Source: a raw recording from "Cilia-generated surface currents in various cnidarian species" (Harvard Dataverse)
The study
Live cnidarians of many groups (corals, anemones, octocorals, hydrozoans, jellyfish and others) were filmed after a concentrated suspension of fluorescent beads was applied, to trace any water movement along the body surface. There are usually three specimens or colonies per species; no treatments or controls are recorded.

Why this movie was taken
It is one recording of a species survey, not chosen for what it shows. It films specimen #3 of the box jellyfish Tripedalia cystophora with 1-5 µm beads (size per the archive). Whether polyp or medusa was filmed, its orientation and the time of bead application are not recorded. It is a single-view magnified colour video under red fluorescence lighting. Beads are bright dots, clumps or clouds, and discs when out of focus; glow enlarges them. Cilia are not labelled and no tissue stain is recorded. No structure is labelled; some objects may be substrate, dish or tools. The round black border is the edge of the optics. 370 frames, 0.0667 s apart, cover 0.0 to 24.6 s of a 25 s video (one frame in 2 kept, shrunk 4.50x, margins cropped, gamma 0.7). Scale unknown. Sinking, leftover flow, animal movement, mucus or camera shifts can also affect bead positions.

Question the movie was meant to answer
Do beads move along the animal's surface, and if so where, in which direction and how steadily?

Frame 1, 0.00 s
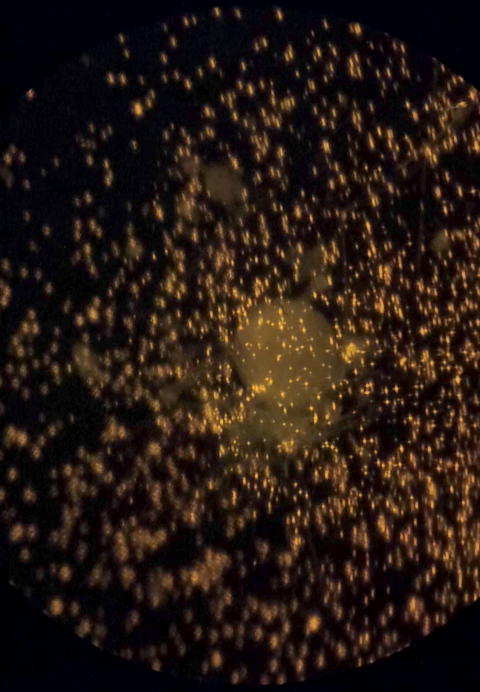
The animal is a box jellyfish, *Tripedalia cystophora*. The rounded, dimly glowing body at the centre is probably a polyp seen from near its oral end, and the faint thin strands beside its lower edge may be tentacles. The life stage is not recorded, and the smaller pale bodies nearby could be other polyps, buds or debris.

A cnidarian body wall has two epithelia, an outer epidermis and a gastrodermis lining the gut, separated by mesoglea. In many cnidarians epithelial cells carry cilia whose beating can drive water or mucus over the surface, clearing particles, carrying food or renewing the water beside the tissue. Contractile epithelial cells can also stir water by bending the body or tentacles. The beads test whether this animal's surface drives such transport: a ciliary current should give sustained, directed bead motion hugging the tissue, whereas sinking or leftover flow should move beads together, even far from it.

At the start, the body is rounded, with scattered beads and a few clumps over it and at its margin. These beads are sharper than most of the surrounding ones, so they probably lie near the body's focal plane, but one frame cannot show whether they are stuck or drifting. The elongated, doubled bead images elsewhere are probably defocus, so they are not evidence of flow.

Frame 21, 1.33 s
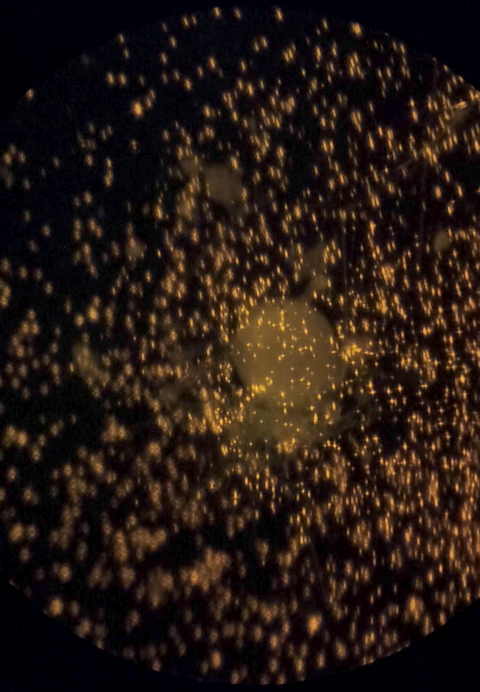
Water is already streaming past this animal, slowly and in one direction, and the body stands in it like a stone in a brook. Free beads enter over the flank that bears the row of clumps, part around the rounded body, creep over its upper part, and run on past the opposite flank with its pale lobe. Beyond that downstream flank more than nine in ten followed beads move, at about 1.8 body widths per minute. The shift over 1.3 s is only about a twenty-fifth of a body width, so it is easily taken for rest.

A second set of beads does not move: some clumps, about half of the beads over the lower body, and many beads settled well away from it, mostly on the upstream side. Their stillness rules out camera drift, and they are probably stuck to epidermis, mucus or substrate.

The drift already reaches beads far from the tissue and parts ahead of the body, which suits leftover flow or convection. Cilia on this body would have to drive a stream much wider than the animal. The body outline does not contract.

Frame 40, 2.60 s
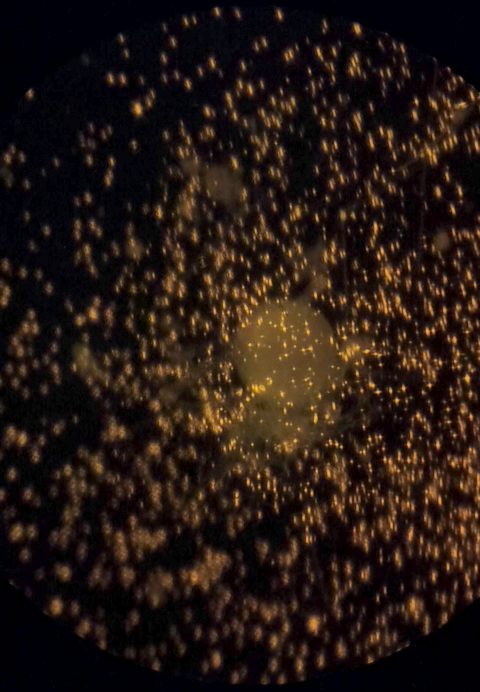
The stream past the animal continues at an even pace from 1.33 to 2.60 s, and it is slowest where it meets the tissue. Beads over the upper body advance at about 0.8 body widths per minute, those sliding around the margin are similarly slow, and beads about half a body width farther out go roughly twice as fast, all with the same heading.

That gradient says something about the driver. Water dragged past a solid body must slow against its surface, whereas beating epidermal cilia should make the layer beside them the fastest; in black corals, ciliary flow is fastest near the tissue boundary (PMC13319206). Here the animal appears to brake the water rather than push it, though beads at different heights share this view and could blur the comparison. Cilia may still beat weakly beneath this drift.

Some flank and lower-margin clumps and about half of the lower-body beads hold their places, so they are probably caught on epidermis or mucus. The body outline and the faint strands show no clear contraction or sweep.

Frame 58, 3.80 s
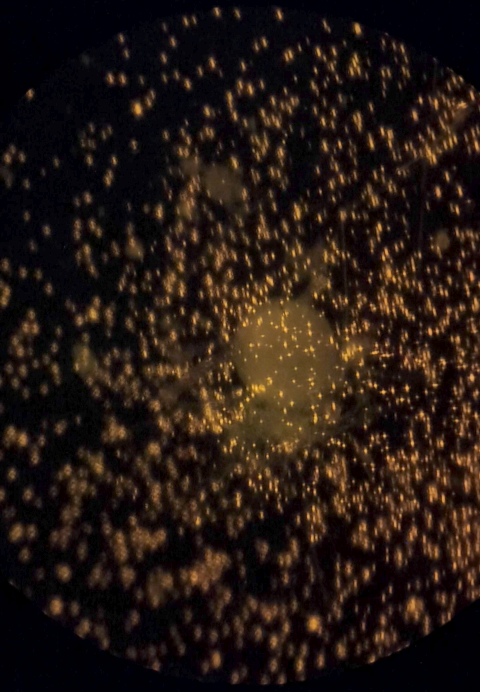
The stream keeps passing the animal from 2.60 to 3.80 s, and some beads that were gathered beside its downstream flank are leaving with it. A short string of beads trails away from the clump at the pale lobe there and travels downstream at about 3.5 body widths per minute, faster than most beads around it. It probably lies a little higher in the water, clear of the slow layer beside the tissue. The rest of that clump stays, so the tissue or mucus at the lobe holds some beads while others slip off.

Beads over the upper body share the downstream heading, with nearly all movers going the same way. About half of the lower-body beads hold still and are probably caught on epidermis or mucus.

If this is a polyp that takes prey with its tentacles, it would gain from such a passing current, which can bring food without any pumping of its own. Cilia could still serve slower cleaning or exchange close to the tissue. The body outline does not contract, and the possible tentacles show no sweep toward a mouth.

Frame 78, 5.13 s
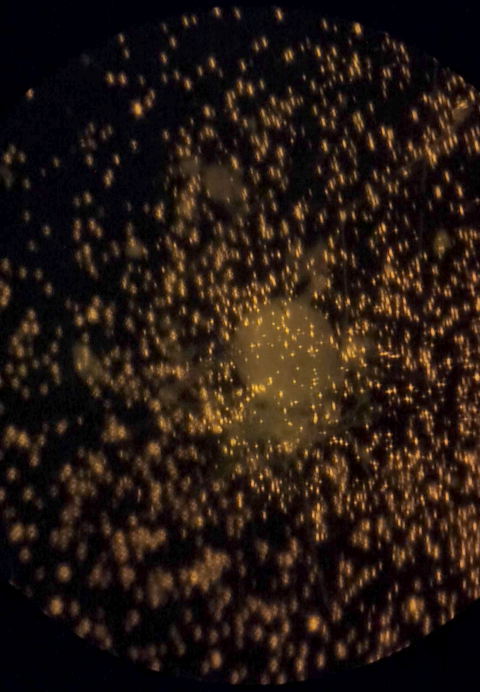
The current past the animal is steady from 3.80 to 5.13 s. Beads downstream still run at about 1.8 body widths per minute and those over the upper body at about 0.8, on the same heading as before. Such constancy over five seconds suits a slow background flow better than bursts of muscular stirring, and the body outline indeed stays constant.

The upper and lower parts of the animal differ in how many beads they hold. Over the upper body about four beads in five creep along, whereas about half of those over the lower body keep their places, as do some clumps along the upstream flank and lower margin. The lower part may be stickier, or its fringe of thin strands may trap particles; alternatively, beads over the upper body may simply ride higher in the water.

The faint strands beside the lower edge vary slightly in visibility, without a clear bend or shortening. If they are tentacles, they are probably being held extended while water and beads pass, with no visible capture response.

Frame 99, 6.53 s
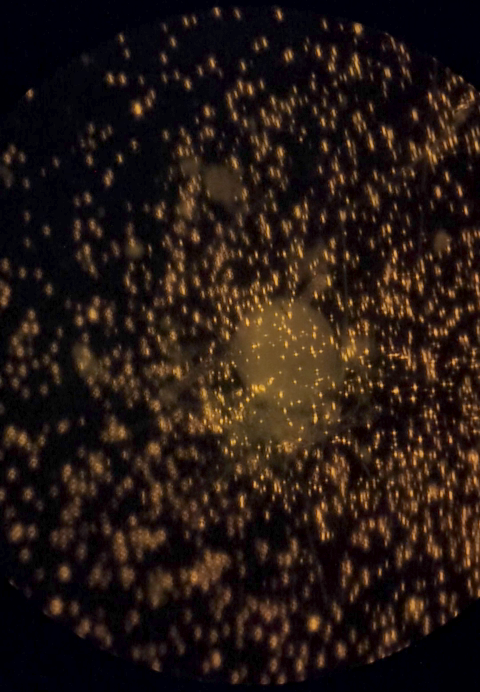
The animal itself stays at rest while the stream closes again behind it. Between 5.13 and 6.53 s, the beads that parted around the body converge beyond the downstream flank and run on together at about 1.8 body widths per minute. The string of beads shed from the clump at the pale lobe is now nearly half a body width downstream of it. No swirl or steady return flow shows behind the body, as expected where viscosity dominates and water slides smoothly around an obstacle.

The beads speed up as they leave the tissue instead of slowing. A ciliary surface should drive beads hardest alongside itself, so this again suits a background flow recovering beyond an obstacle.

Over the upper body about four beads in five still creep downstream; about half of those over the lower body are held on epidermis or mucus. Held beads cannot report ciliary beating beneath them, so weak beating remains possible. The body outline and the faint possible tentacles do not contract or sweep.

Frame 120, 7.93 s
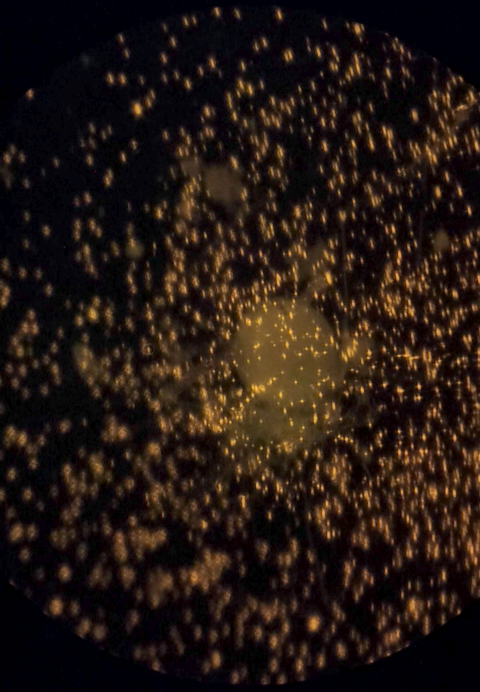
The stream keeps flowing past the resting animal from 6.53 to 7.93 s, at about 1.8 body widths per minute downstream and less than half that over the upper body. What changes is that beads build up on one of the animal's projections: a bright clump grows on a small pale knob beside the upper margin. The knob stands in the path of beads rounding the body, so they could be sticking to its surface or to mucus on it, although a clump rising into focus would also brighten.

If the knob is a contracted tentacle or its tip, this is how a passive catcher should work: the water brings particles and the surface holds them. Nothing here shows stinging cells firing, and inert beads need not trigger them.

Most beads over the upper body still creep downstream, while more than half of those over the lower body, with some of the clumps, stay in place. Any mucus holding those is not visibly sliding. The body outline and the faint strands hold still.

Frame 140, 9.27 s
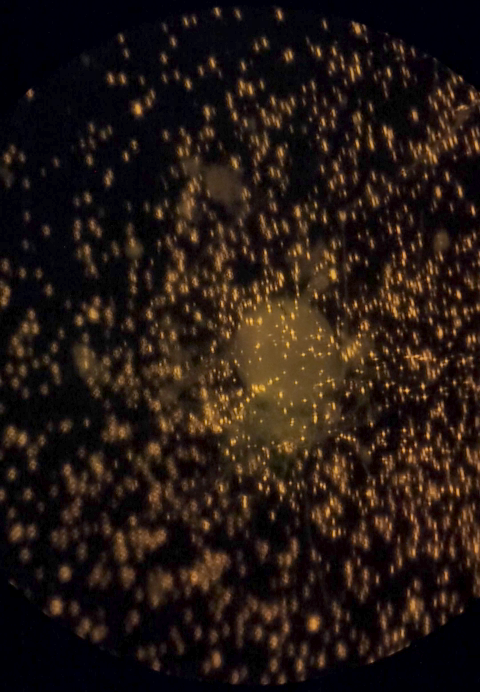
The bead clump on the pale knob beside the animal's upper margin begins to come loose. Between 7.93 and 9.27 s it creeps about a twentieth of a body width outward and downstream, mostly in the second half of the interval, while the knob beneath it stays put. Beads around it are also moving, with the stream that rounds the body, so the clump is probably being pushed off by the water rather than carried by a flexing tentacle.

If this is a polyp, the knob could still be a contracted tentacle: cubozoan polyps bear tentacles, and in this species they later shrink into the medusa's eye-bearing rhopalia (PMC4105575). Some small pale bodies I listed as other polyps, buds or debris could therefore be tentacle parts.

The stream itself is unchanged: downstream beads run at about 1.7 body widths per minute and those over the upper body at about half that or a little more. Clumps along the lower margin and more than half of the lower-body beads remain held, and the body outline does not contract.

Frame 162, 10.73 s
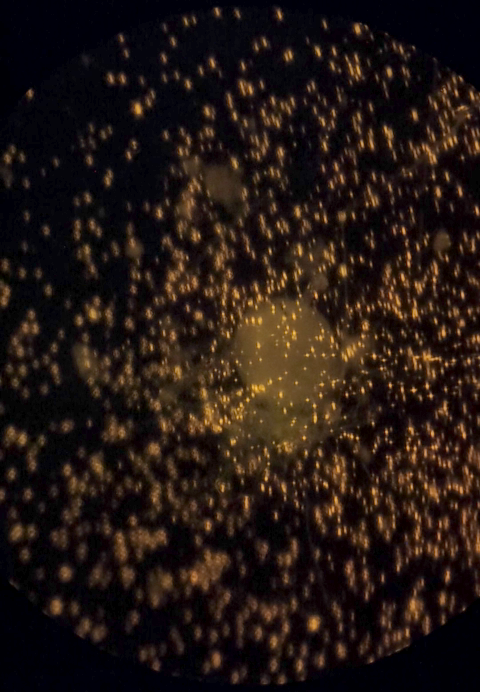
The clump that had gathered on the pale knob breaks away from it, moves downstream and lodges beside a thin strand. From 9.27 to about 10.1 s it covers a tenth of a body width, at about 7 body widths per minute, then stops dead at the strand, dims briefly and partly recovers. The knob it left hardly moves, so a flexing knob did not carry it.

Its heading follows the stream rounding the body, but it goes several times faster than most beads nearby. It may have swung up into quicker water, or a tentacle or mucus thread too faint to see may have tugged it. Its sudden stop suggests that the strand caught it, as a sticky tentacle would, although the two might only overlap in this view. The brief dimming probably means that the clump turned or shifted in focus.

The beads around it are not at rest: those over the upper body and beyond keep drifting downstream at about 0.7 and 1.8 body widths per minute. Most lower-body beads remain held, with no sliding of the layer holding them.

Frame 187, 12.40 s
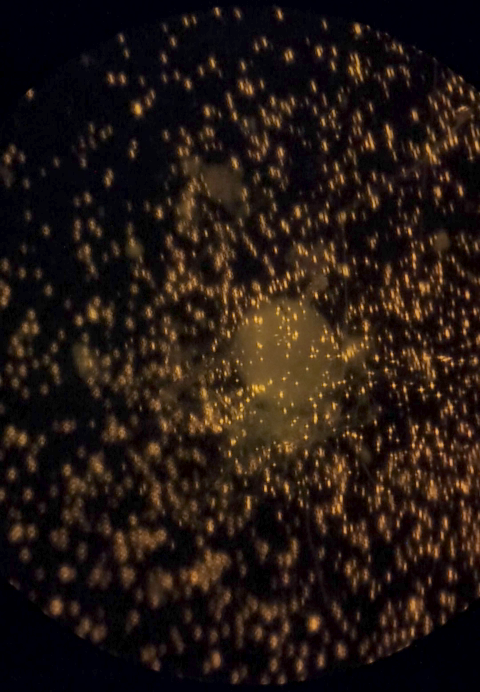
The clump stays caught beside the thin strand from 10.73 to 12.40 s while the stream keeps running past it. Beads beyond the downstream flank still move at about 1.7 body widths per minute, and about three in four of those over the upper body creep the same way. A loose clump would have been carried on with its neighbours, so its standing still strengthens the case that the strand, or mucus on it, is holding it against the current.

If the strand is a tentacle, it neither shortens nor sweeps toward the body with its catch. A cnidarian tentacle often needs chemical as well as mechanical cues before it brings prey to the mouth, so plain beads may simply be ignored. A fibre on the substrate would hold a clump just as passively.

More than half of the lower-body beads, with clumps on the upstream flank and lower margin, also keep their places. The body outline does not contract. Ciliary beating remains untested wherever beads are held.

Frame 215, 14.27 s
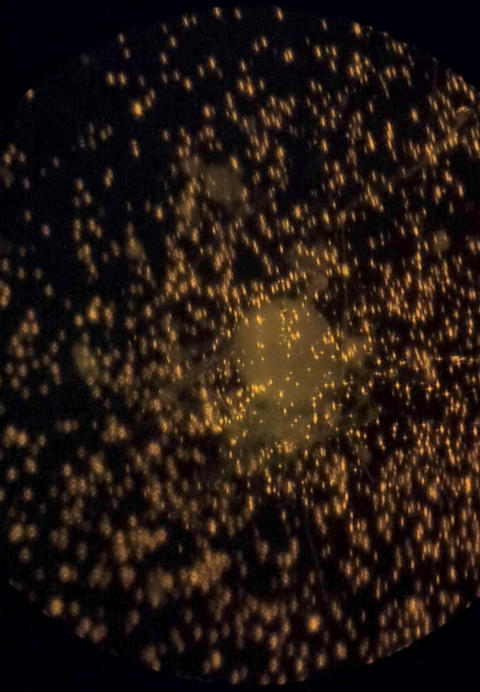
The animal rests while the stream continues from 12.40 to 14.27 s, at about 1.7 body widths per minute downstream and 0.7 over the upper body. Only about a third of the followed lower-body beads now move, compared with about half at the start. Beads are probably settling onto that part or sticking there, and the clump on the thin strand is still held too.

Several thin strands around the body are easier to make out at 14.27 s, but they have not moved. Fewer drifting beads now veil them, so this is probably a contrast change rather than tentacles extending. Their spread on several sides would fit a polyp holding its tentacles out, and some of the pale bodies farther away could be tentacle tips, though I cannot trace a continuous connection.

If they are tentacles, they stand in a current they did not make, which can carry particles onto them without any pumping. None visibly bends or shortens, so neither prey capture nor muscular stirring is evident. Fibres on the substrate could look similar.

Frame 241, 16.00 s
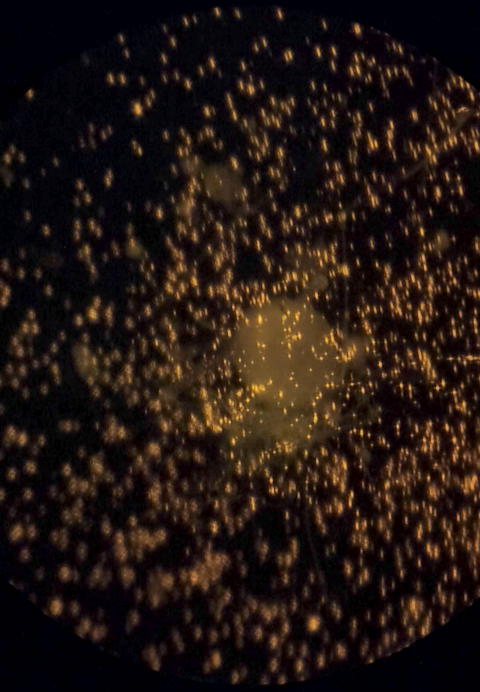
Water well above the animal's layer is moving too, and much faster. From 14.27 to 16.00 s a dim, blurred object enters far upstream of the body and travels about 0.4 body widths, roughly 15 body widths per minute, across sharper beads that stay put. It is probably a bead clump or mucus floc high in the water, well outside the focal plane.

Its heading is close to that of the slow stream at the animal's level, where downstream beads run at about 1.7 body widths per minute and those over the upper body at about 0.6. The same direction at two very different speeds is what a background current does above a surface: it runs freely higher up and is held back against substrate and tissue. A small swimming organism could also cross the view, but its straight, even path makes drift likelier.

An animal-driven current should instead weaken away from the body. Over the lower body most beads remain held, the clump on the thin strand has not moved, and the strands neither bend nor shorten.

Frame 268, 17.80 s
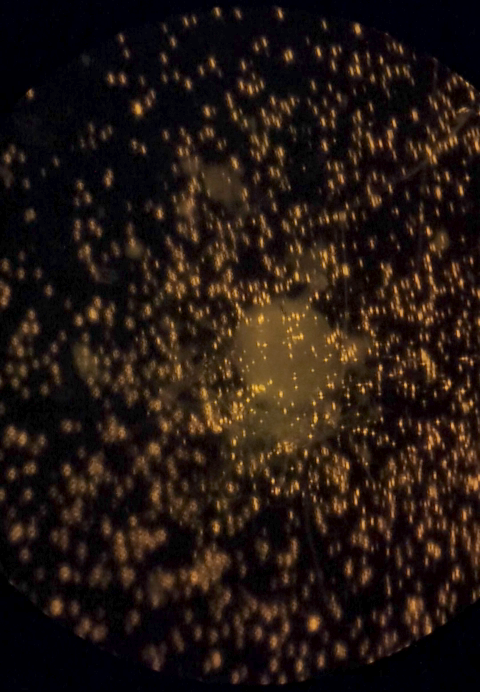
The current above the animal now shows itself at three places. From 16.00 to 17.80 s the first dim, blurred object moves on about half a body width, a second enters farther out along the same side, and a third, fainter one enters level with the body. All three run nearly parallel at about 15 body widths per minute, so they are probably bead clumps or mucus flocs carried by one stream, and swimming organisms become unlikely.

Their paths stay parallel instead of converging on the body, which argues against ciliary intake. Leftover flow or convection is the simpler driver, and it can explain the slow stream at the animal's level as well: beads there share the main heading, at about 1.7 body widths per minute downstream and 0.6 over the upper body.

This drift does not dislodge the clump on the thin strand, the clumps on the upstream flank and lower margin, or the roughly two thirds of lower-body beads that are held. The body outline and possible tentacles show no clear contraction, so muscle is not driving this water.

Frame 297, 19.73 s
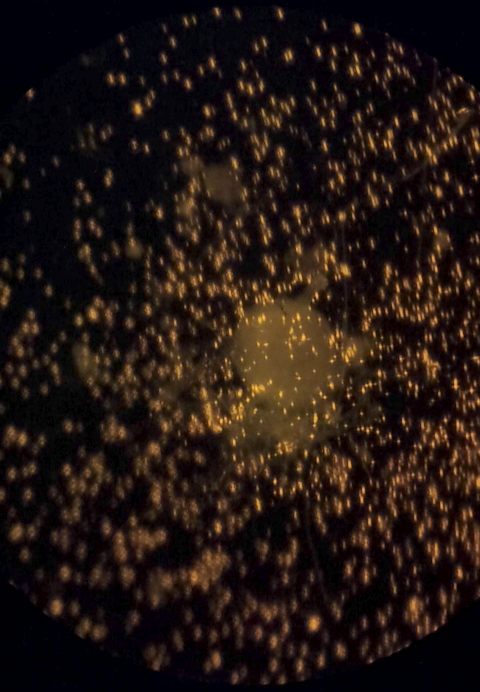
The water above the animal keeps streaming past from 17.80 to 19.73 s. The second blurred object moves inward by about half a body width at an even pace; the first goes on for a similar distance before it is lost among beads nearer the body, and the third, fainter one keeps pace below it. None bends toward the animal or visibly speeds up, although ciliary intake should draw particles in and quicken them as they approach. The parallel, steady paths fit leftover flow or convection.

At the animal's level the same current creeps on, at about 1.6 body widths per minute downstream and 0.7 over the upper body, slightly slower than at the beginning. A leftover flow dying away would do that, although beads sinking into slower water near the surface would look the same.

Against the upstream side of the lower body, beads have gathered into a compact cluster that now stands out. The animal's fringe is probably catching what the current brings. The body outline and possible tentacles do not visibly contract or bend.

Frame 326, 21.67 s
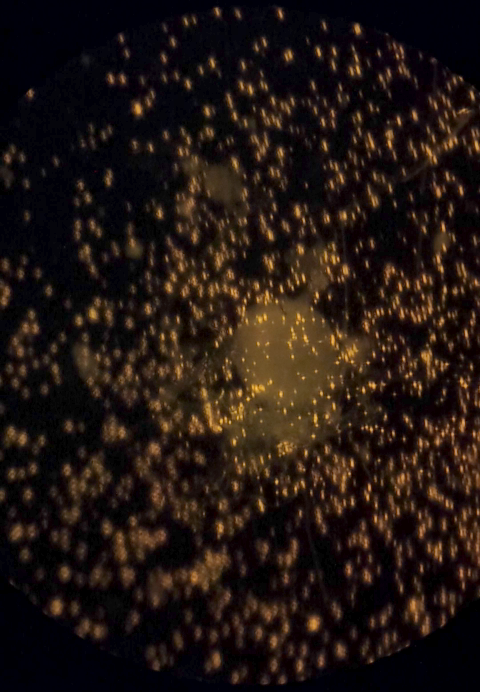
The current continues past the resting animal from 19.73 to 21.67 s. Far from the body, the second blurred object advances about another half body width and merges with a sharper bead group that itself stays in place, which supports a floc or bead clump drifting high above the settled layer. It holds its pace and heading, with no pull toward the animal, so leftover flow or convection remains the better explanation.

At the animal's level, about three in four beads over the upper body still creep downstream at about 0.6 body widths per minute, and those beyond the downstream flank run at about 1.6. The slow layer therefore persists over the tissue itself, as water dragged past a surface should behave.

About two thirds of the lower-body beads, the clump on the thin strand, and the clusters on the upstream side and lower margin are held. Whatever holds them is not visibly sliding, and the body outline and possible tentacles do not contract or bend.

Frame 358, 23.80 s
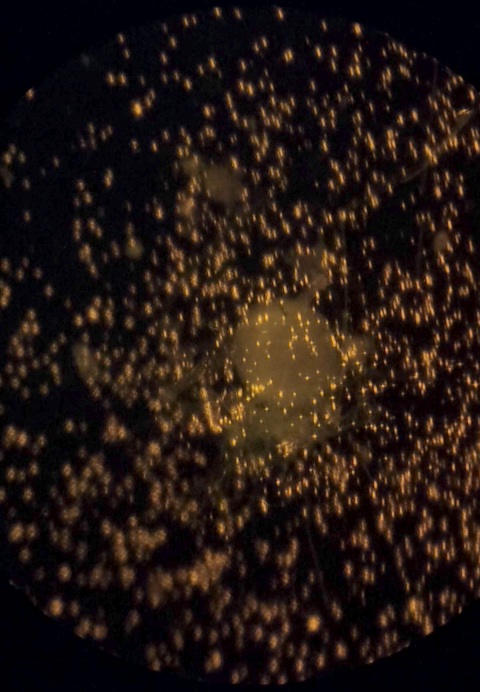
The stream past the animal persists from 21.67 to 23.80 s but is weaker than at the start: beads beyond the downstream flank run at about 1.4 body widths per minute, down from about 1.8, and those over the upper body at about 0.5, down from about 0.8. The animal has shown no matching change in posture. A background flow running down, or beads sinking closer to surfaces, explains the decline better than a change in the animal's activity.

High above, the second blurred object can still be followed for about half a body width beyond the bead group, and another faint one travels on a similar heading farther out. The upper water is therefore still moving, though both stay well clear of the body.

Over nearly 24 seconds, then, beads do travel over this animal, slowly and in one direction, but probably on a current it did not make. If it is a polyp, that would fit a predator waiting for water to bring prey to its tentacles. Ciliary beating beneath held beads remains untested.

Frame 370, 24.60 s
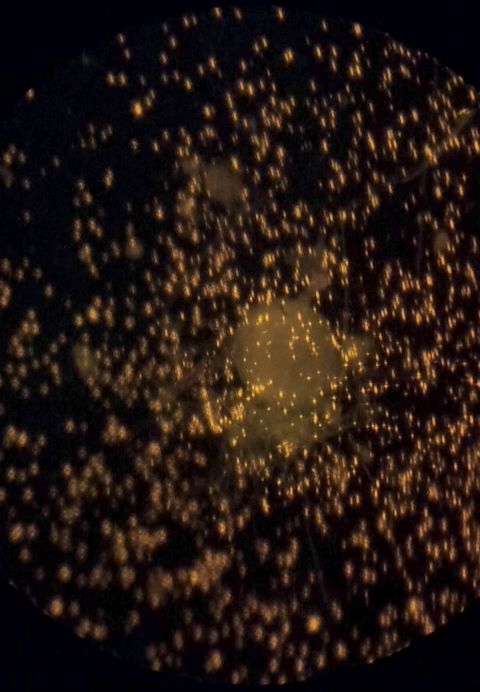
The animal stays at rest to the end of the recording while the stream still slips around it. From 23.80 to 24.60 s, beads beyond the downstream flank move at about 1.3 body widths per minute, and most of those over the upper body keep creeping the same way at about half that speed. About two thirds of the lower-body beads and the larger clumps remain held, and the clump on the thin strand has barely shifted since it lodged. The body outline does not contract, and the possible tentacles vary only in visibility.

This short interval extends the same result to the whole film. Surface beads are transported steadily in one direction, but the pattern is that of water flowing past an obstacle: it parts ahead of the body, slows against it, rejoins behind it and runs much faster high above. Any ciliary contribution in this specimen was therefore too weak, slow or close to the tissue to stand out from that background drift.

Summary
*Tripedalia cystophora*, probably a polyp seen near its oral end, stayed at rest for 24.6 s: its body did not contract and its possible tentacles did not clearly sweep. The water around it did not rest. A slow stream of beads entered over one flank, parted around the body, crept over its upper part and rejoined beyond the opposite flank, always on the same heading. Meanwhile many settled beads, about half rising to about two thirds of the lower-body beads, and several clumps stayed put, probably caught on substrate, epidermis or mucus. The stream was slowest beside the tissue and about twice as fast half a body width away. From 14.3 s to the end, blurred objects high in the water ran nearly parallel to it, at about 15 body widths per minute. This is how a background current behaves as it passes an obstacle; ciliary flow should be fastest near the tissue, as in black corals (PMC13319206). Beads also gathered on a knob beside the upper margin, and that clump then broke away and lodged by a thin strand. A resting polyp catching what the water brings would fit this, but the life stage is unrecorded.

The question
Yes, beads move along the surface. They travel from the flank with the row of clumps toward the flank with the pale lobe, around both sides and over the upper body. The movement is steady, slowing gradually: from about 0.8 to 0.5-0.6 body widths per minute over the upper body, and from about 1.8 to 1.3 downstream. More than nine in ten moving beads there share the main heading. The drift reaches far beyond the tissue, slows against it and is fastest high above, so leftover flow or convection is the likely driver. The movie cannot exclude a weak ciliary contribution, because beads at different heights share one view and held beads report nothing. No dead or cilia-arrested animal was filmed for comparison.

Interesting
1. The share of lower-body beads that move falls from about half to about a third, while most upper-body beads keep drifting, and a compact cluster forms against the upstream side of the lower body. Stickiness, mucus or a fringe of strands could trap particles there, or the beads could lie at different heights. Confidence is moderate for the contrast, low for the cause. Mucus staining, focal stacks and tracking beside dead or fixed animals would separate these.

2. One clump gathered on a pale knob, broke away and stopped beside a thin strand at about 10.1 s, then stayed there to the end while the stream ran past, with no visible bending or shortening. If the strand is a tentacle, it may hold inert particles without triggering capture. Confidence is moderate that the clump is held, low for the strand's identity. Filming tentacles offered plain beads, prey-extract-coated beads and live prey would test this.

3. The stream weakened by about a quarter while the animal's posture did not change. A dying leftover flow would do this, as would beads sinking into slower water; a weakening of cilia is possible but less likely. Confidence is moderate for the decline, low for the cause. Filming after a long settling time, with and without arrested cilia, would decide.

